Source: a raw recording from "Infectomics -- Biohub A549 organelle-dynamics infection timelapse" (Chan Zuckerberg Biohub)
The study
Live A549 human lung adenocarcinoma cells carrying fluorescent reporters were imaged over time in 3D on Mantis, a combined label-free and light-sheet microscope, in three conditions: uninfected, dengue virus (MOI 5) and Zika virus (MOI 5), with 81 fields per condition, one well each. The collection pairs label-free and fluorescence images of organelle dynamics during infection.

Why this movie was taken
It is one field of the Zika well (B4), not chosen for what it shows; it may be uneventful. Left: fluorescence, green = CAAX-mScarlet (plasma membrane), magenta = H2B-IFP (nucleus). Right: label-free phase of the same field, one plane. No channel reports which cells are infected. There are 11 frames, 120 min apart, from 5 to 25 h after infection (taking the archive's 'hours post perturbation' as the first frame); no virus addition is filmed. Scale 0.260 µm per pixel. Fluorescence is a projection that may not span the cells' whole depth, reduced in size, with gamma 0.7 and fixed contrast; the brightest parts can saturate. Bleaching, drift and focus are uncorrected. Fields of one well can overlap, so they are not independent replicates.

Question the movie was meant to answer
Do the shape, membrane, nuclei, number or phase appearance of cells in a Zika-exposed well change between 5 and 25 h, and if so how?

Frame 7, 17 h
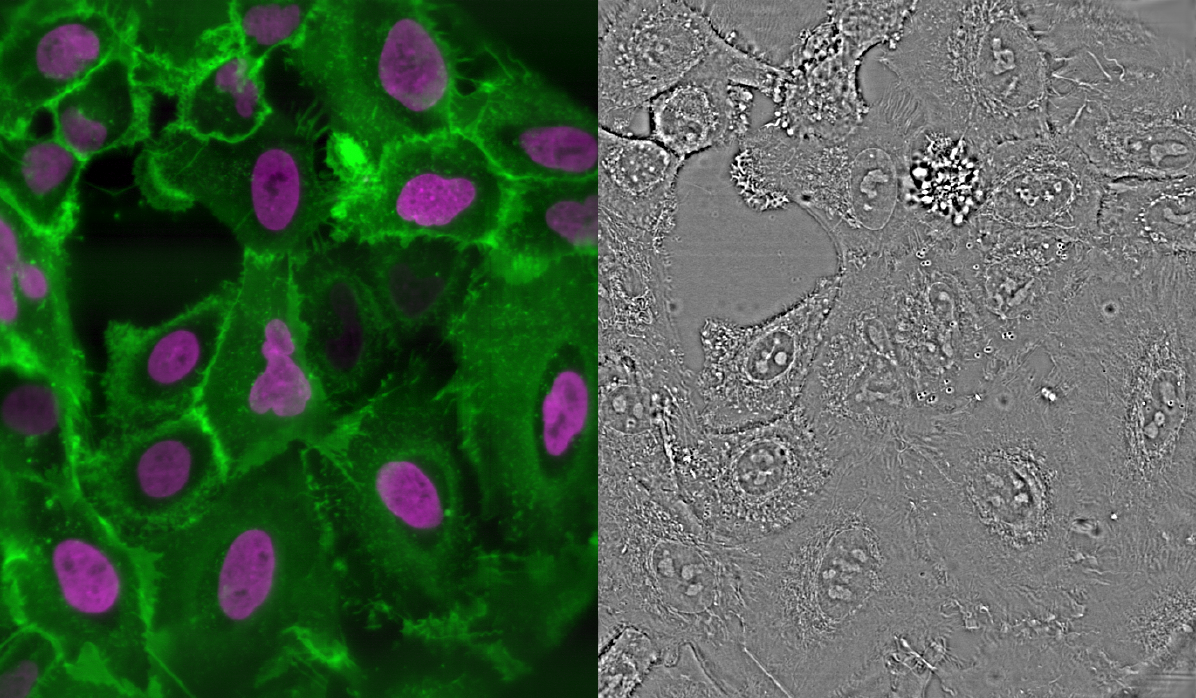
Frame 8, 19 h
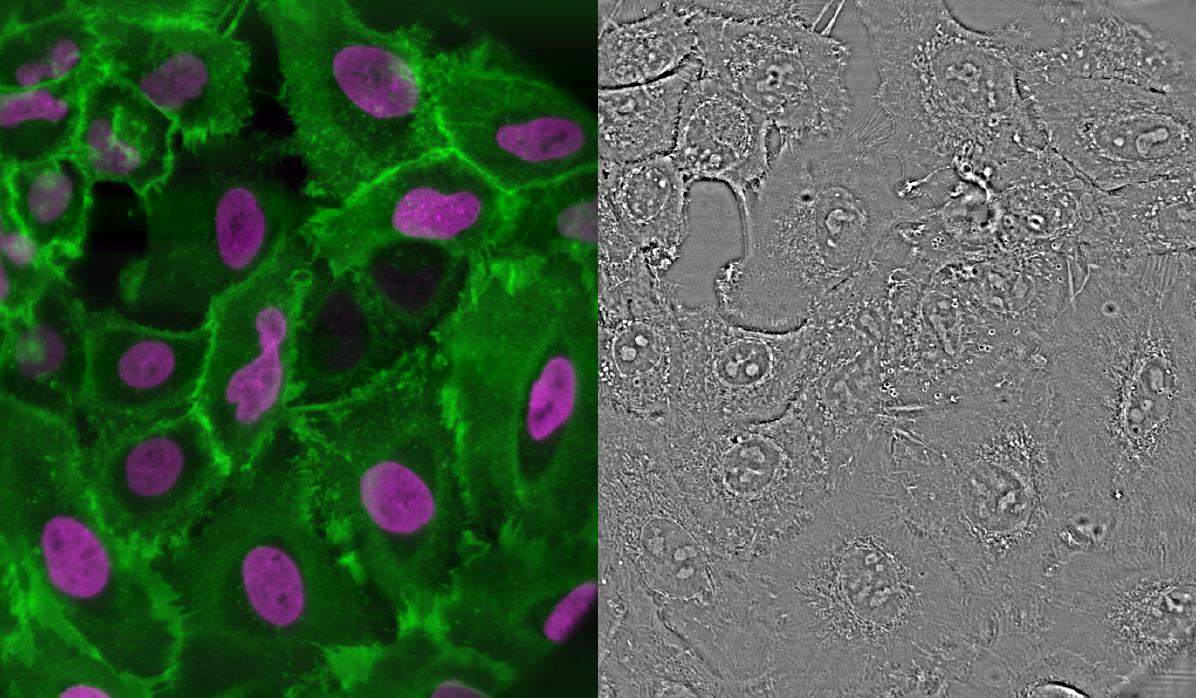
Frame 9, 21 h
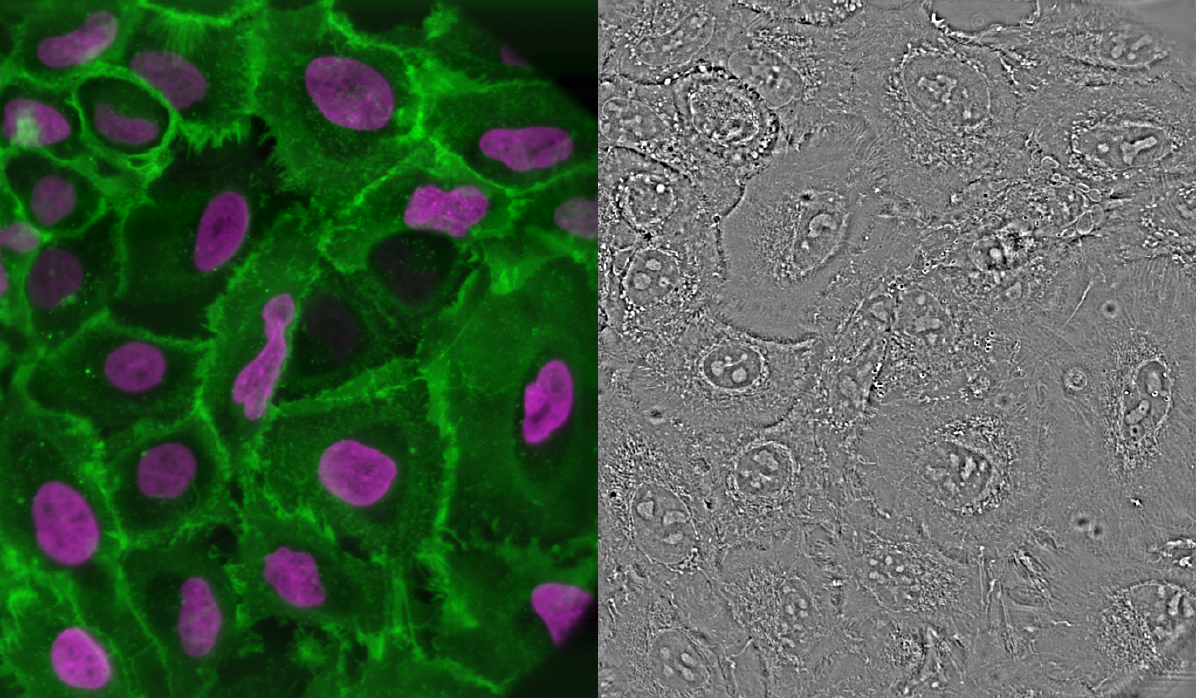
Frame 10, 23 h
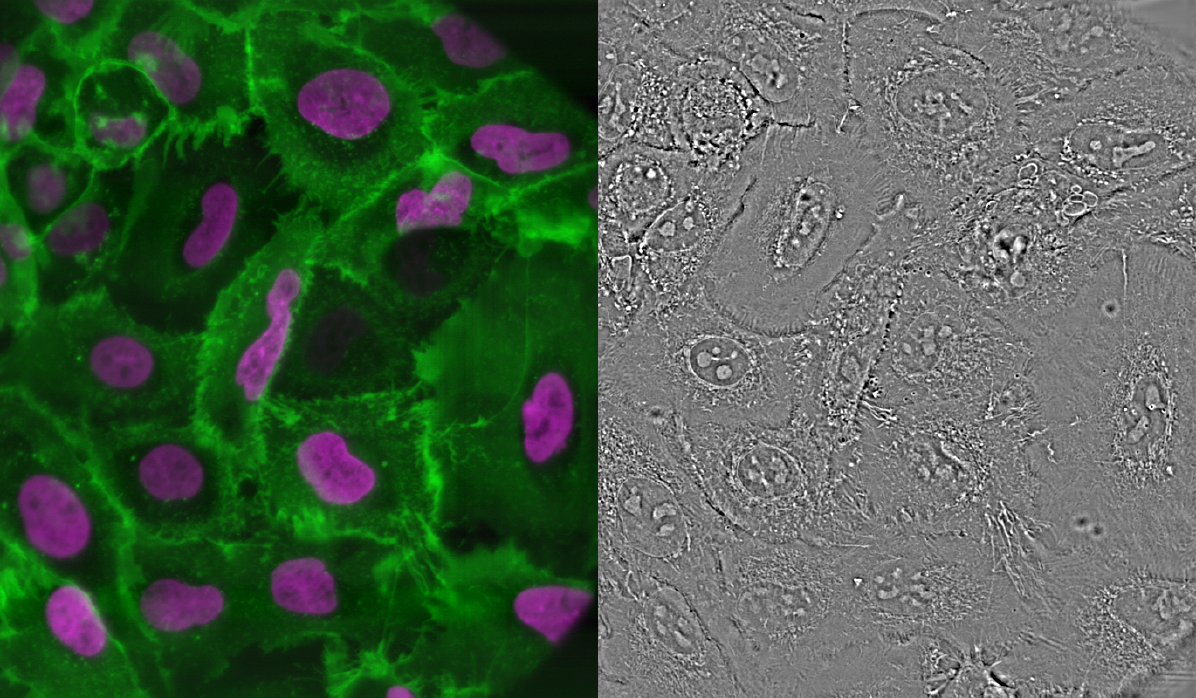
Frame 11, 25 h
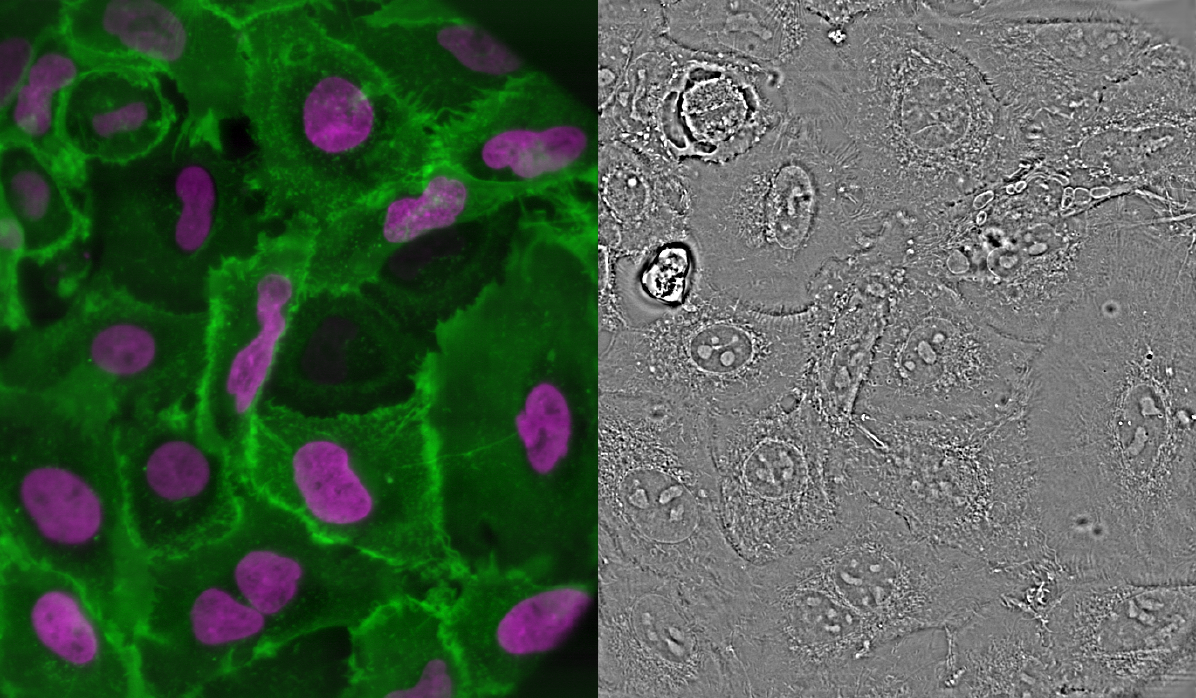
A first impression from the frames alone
Ring-like perinuclear vesicles build up only in the cell next to a death site. After the refractile clump appears at 17 h and collapses at 19 h, ring-like vesicles appear around the neighbouring nucleus and increase through 25 h. The nucleus stays present but becomes bent. The order and position suggest that a living epithelial tumour cell is engulfing and digesting its neighbour. ER-derived vacuolation, known for Zika, is the main alternative, and would make this one of the few cells here with a virus-like change.

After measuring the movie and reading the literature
Ring-shaped vacuoles in three cells, two near corpses
In two of three fields from one Zika-exposed well, three living lung tumour cells gained clear, thin-walled bubbles late in the movie; two of the three had touched a dying cell, but whether the bubbles come from swallowed remains, from the virus or from general stress was not tested.

The cause of these rings is untested: nothing here marks infection, endosomes, lysosomes or ER, the phase is one plane, the count is unblinded, and my automatic ring detector failed. Its raw hits were similar in Zika and control fields, so the contrast below rests on inspection by eye.

What is seen is this. In the main field a neighbour with a spread nucleus at 15 h is a refractile, CAAX-bright clump at 17 h. The surviving cell shows no rings at 17 h, about five faint ones at 19 h, nine at 21 h and ten at 25 h. They are smooth and 1.4-5.1 µm wide. The number roughly levels off after 21 h, and the rims brighten, which focus could help to cause. The nucleus was notched before the rings.

Three ring cells were found in six movies: this one and two in Zika field 001003. The other Zika field, two uninfected fields and one dengue field showed none; controls were examined at full size at 23 and 25 h only. The dengue ring hits examined were H2B-positive nuclear lobes. Each condition has one well, so a virus effect is not established.

Two of the three ring cells touched a fragmenting cell at 17 h, which favours the first reader's engulfment idea. The third was about 45-57 µm from that corpse and its fragment, but I did not track it back. Against engulfment, the main-field remnant lies over a different, dim cell at 21-23 h, while most rings are on the far side of the surviving nucleus, and no H2B or refractile matter is seen in them. One uninfected cell holds an H2B-positive, CAAX-bounded remnant and has no clear rings; that is one cell.

The CAAX rim, the best clue to identity, is split: 4 of 4 measured rings in 001003 but 2 of 8 in the main field. I put swollen endocytic vacuoles at 40%, engulfed material at 30%, ER-derived vacuoles at 15%, trapped vesicles at 10%.

Could processing make this? Closed, moving, reshaping rings with matching CAAX outlines in some are not a reconstruction artefact, but filtering sharpens rims, and the projection and single plane can place overlying objects inside a cell.

The record reports nothing on this. The nearest paper opened, PMC9555206, already describes Zika-induced vacuoles in neural progenitors; PMC7448217 describes epithelial engulfment. What remains new is a live sequence in three A549 cells. Blind scoring of all 243 fields for rings and corpse contact would decide it.

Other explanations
Engulfed neighbour or its blebs in swelling phagosomes (first reader), about 30%. For: clump 17 h then rings 19 h; the same order in 001003 (fragmenting cell touching at 17 h, rings 21-25 h); that corpse's blebs are CAAX-rimmed and similar in size; so 2 of 3 ring cells. Against: no H2B or refractile content seen in rings; remnants over another cell at 21-23 h; the one uninfected cell that looks like an engulfer (H2B-positive, CAAX-bounded remnant in its curved nucleus) has a granular inclusion and no clear rings, but n = 1. 
ER-derived Zika vacuolation, about 15%. For: ring cells only in the Zika well (2 of 3 fields against 0 of 3 others), perinuclear, late, known for Zika; the mostly absent CAAX rim in the main movie fits it. Against: CAAX rims in 001003; very few cells; infection unknown. 
Vesicles or blebs trapped over or between crowded cells, about 10%. For: one plane, overlapping cells, some rings at the border. Against: rings stay round the nucleus for 6 h. 
Swollen mitochondria, focus artefact or other, about 5%: several rings are larger than mitochondria and closed, and they move and reshape with the cell.

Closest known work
Nearest opened: PMC9555206 (passages on 'vacuole'). Zika induces vacuoles in human neural progenitors (virion-associated, membrane-delimited vacuoles at 9-16 h, more at 72 h; 217 of 247 infected cells vacuole-positive), and it cites massive ER-derived vacuolation with paraptosis-like death in HeLa, fibroblasts and astrocytes. Same: Zika, vacuoles, overlapping time window. Differs: cell type, electron microscopy, no live membrane reporter, no relation to a dying neighbour. Left as new: only the live sequence in three A549 cells, with partial CAAX rims and corpse contact in two. 
PMC7448217 (opened at passages): airway epithelial cells engulf apoptotic cells; no virus and no clear vacuoles. 
PMC7349056 (opened, no match for vacuoles): Zika in A549. 
Not opened, abstracts only: PMC4329815 (enlarged macropinosomes, methuosis); PMC4018392 (tick-borne encephalitis virus, vacuoles and dilated rough ER in Caco-2); PMC7697661 (vacuoles in Zika-infected neural progenitors). 
The original Zika paraptosis report was not found; the id I tried from memory was not in the collection.

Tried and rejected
Closed-loop ring detector: found none of the visible rings; tuned version found a minority with many nucleolus and edge hits and gave similar raw counts in control and Zika fields, so it neither supports nor excludes a difference. Dengue ring hits examined were H2B-positive nuclear lobes or micronuclei. 25 h debris maximum rejected as it hit the ring/edge area. CAAX rim test mixed: 2 of 8 rings in the main movie, 4 of 4 in 001003. Not done: tracing the third ring cell back in time, counting all corpse contacts per movie, blind scoring.

